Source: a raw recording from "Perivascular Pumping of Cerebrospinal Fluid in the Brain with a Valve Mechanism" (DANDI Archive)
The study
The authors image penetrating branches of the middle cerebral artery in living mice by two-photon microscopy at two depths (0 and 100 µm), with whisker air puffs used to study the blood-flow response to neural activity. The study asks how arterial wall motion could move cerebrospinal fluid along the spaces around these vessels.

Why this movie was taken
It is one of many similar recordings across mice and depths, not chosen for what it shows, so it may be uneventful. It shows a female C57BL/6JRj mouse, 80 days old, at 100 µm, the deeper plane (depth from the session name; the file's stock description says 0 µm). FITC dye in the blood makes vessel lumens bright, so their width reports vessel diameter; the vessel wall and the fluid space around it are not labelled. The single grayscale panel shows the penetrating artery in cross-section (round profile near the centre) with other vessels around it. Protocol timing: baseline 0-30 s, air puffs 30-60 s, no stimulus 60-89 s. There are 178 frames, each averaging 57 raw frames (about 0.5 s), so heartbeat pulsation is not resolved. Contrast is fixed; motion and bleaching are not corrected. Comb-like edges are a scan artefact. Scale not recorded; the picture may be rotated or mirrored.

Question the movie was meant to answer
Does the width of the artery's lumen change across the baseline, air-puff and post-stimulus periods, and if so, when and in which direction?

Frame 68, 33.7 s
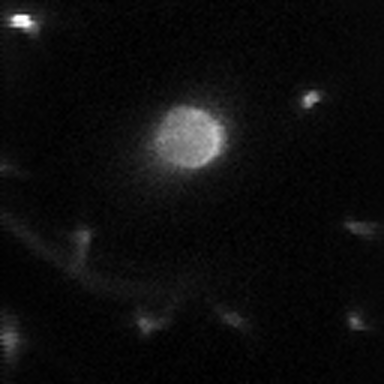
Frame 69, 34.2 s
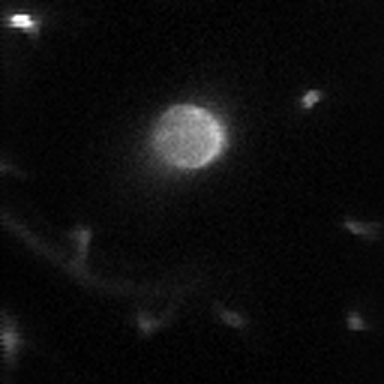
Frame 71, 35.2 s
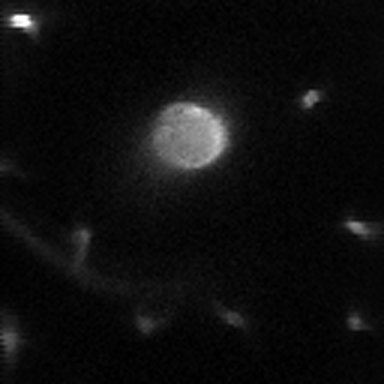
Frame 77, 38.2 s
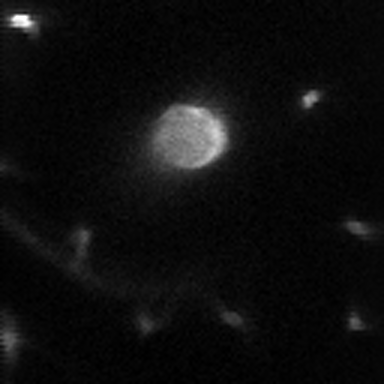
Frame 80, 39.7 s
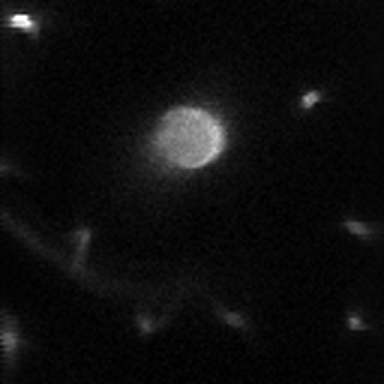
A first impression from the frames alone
The two large dilations start only about 27 s apart, although the puffs last 30 s. Seen: the first large widening starts near 33.2 s and the third near 60.4 s, about 27 s apart, and the third reaches a similar or slightly larger peak (about 17% against 15%). The interval does not depend on a constant error in the protocol clock. Inference: fixed-latency responses to puff onset and offset should start about 30 s apart, so either the third has a latency about 3 s shorter or offset does not trigger it. Earlier movement or arousal, anticipation of the end of a repeated 30 s train, or a rebound of muscle tone could each advance it. According to the earlier notes, one companion recording began widening slightly before 60 s, which fits a cause other than offset alone.

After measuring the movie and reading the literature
Artery's end-of-puffs widening starts early and irregularly
In one mouse brain artery two large widenings, near the start and end of a 30-second whisker-puff train, began only about 27 seconds apart, and in five companion recordings the matching gap was also below 30 seconds but varied, so a simple fixed-delay reaction to puffs starting and stopping fits poorly, unless the puffs were not delivered as stated.

What cannot be tested comes first. There is no puff trigger log, no behaviour record, no statement of whether the mice were awake and no recording without puffs, so the cause stays inferred.

The pixel observation holds. The artery widens from 33.25 s and again from 60.40 s, to 15.9% and 17.6% above baseline. Sliding one rise over the other gives 27.2 s at all thresholds. The widening is plain in the frames; tissue shifts about one enlarged pixel. Half-second averaging is not responsible: synthetic events 30 s apart came back as 30.00 s, SD 0.07.

The companions agree, with reservations. The interval is under 30 s in 6 of 6 movies, including all 4 with a clear late rise; means are 27.3-27.9 s by three measures. By movie p is about 0.01; by mouse, n=4, it is 0.033-0.051. The first half-rise is tight (SD 0.24 s); the second is looser (SD 1.30 s, Levene p=0.04). This argues against one fixed delay after onset and offset of a 30 s train.

Several results go against a strong reading. The late rise is weak in two movies, which vanish at a 3-point threshold. Correcting for my choosing the window afterwards, evidence that late rises cluster runs from p=0.002 to 0.15. My search range was centred near the mean I found, which could bias the weak movies. Only 1 of 4 clear late rises, in 16006623, starts before the nominal end, at 58.55 s; three start after it. No consistent movement precedes them.

I infer that the first dilation is the ordinary stimulus-locked response. It begins about 2.9 s after the stated puff start, slow beside awake pial timing, so the puffs may have started late. A constant shift cannot shorten the interval; a train of 27-28 s would explain the mean but not the spread.

Known biology covers the late event in kind. With 30 s puffs in awake mice, running rises at onset and offset, and smooth-muscle calcium drops early and again at 20-30 s (PMC9780254), although diameter there returned to baseline afterwards. A model allows two or three dilation cycles (PMC13138759). Extra rises at 39-51 s here, in 4 of 6 movies from two mice, are compatible. Anticipation has little support: the recording-order trend is not significant.

The source paper could not be opened. What is left as new is the per-recording timing. Puff triggers, behaviour video and randomised train lengths would decide it.

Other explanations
1) Delivered train not 30-60 s: late start and/or about 27-28 s long. FOR: all 6 first onsets lie at 32.5-33.25 s, slow beside a pial peak at 1.3-2 s after a 0.3 s stimulus; mean interval about 27-28 s. AGAINST: a constant clock error cannot shorten the interval, and a fixed train cannot give a 25-29.5 s spread unless offset latency varies. About 22%. 
2) True offset response, shorter and variable in latency. Fits 3 of 4 clear late rises; fails for 16006623 if the nominal clock is right. About 12%. 
3) Chance or stimulus-paced vasomotion near 60 s. The corrected clustering test does not exclude it at 3-3.5 points (p=0.04-0.15); the interval search (23-33 s) is centred near the mean found, which could pull weak movies there. Few baseline rises (0-1 at 5-29 s in all movies) speak against it. About 10%. 
4) Anticipation of the train's end. One of 4 clear late rises precedes nominal end; recording order rho=-0.64, p=0.17. About 4%. 
5) Focus, motion or averaging artefact. Checks speak against it. About 2%.

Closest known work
Nearest: PMC9780254 (opened at passages). 30 s whisker air puffs, awake mice, penetrating arterioles in cross-section. Same: early and late phases in a sustained train; running, and in a chronic window astrocyte calcium, timed to onset and offset. Different: the passages give averaged traces and report no discrete arterial dilation at train end. Left as new: the per-recording interval below 30 s with a tight first and loose second start. 
PMC13138759 (passages): model with two to three dilation cycles in 30 s; predicts undershoot, not dilation, afterwards. 
PMC10923894 (passages): 5 s puffs dilate arterioles more when mice start running. 
PMC7481125 (passages): pial timing, 0.3 s stimuli. 
PMC12886521 (passages): 5 s puffs; no dilation with spontaneous whisking, which goes against an arousal account by whisking alone. 
PMC12567072 (passages): used only to identify the source paper.

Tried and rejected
A check: seed below the lumen, trace contaminated; replaced by a check. A check: library error. Flank-plus-trend fits slipped to other lags (e.g. 23.7 or 32.5 s) in 16006604, 16006611 (one threshold) and 16006623; plain correlation used. Hinge onsets of the weak late rises are poorly bounded: 57.6-63.2 s in 16006597, 57.0-59.5 s in 16006584, and 16006584 varies from 24.9 to 27.7 s by method. A check's clustering test did not allow for post-hoc window choice; replaced by a check. Movement residuals gave no stand-in for puff times. Trial order not significant.

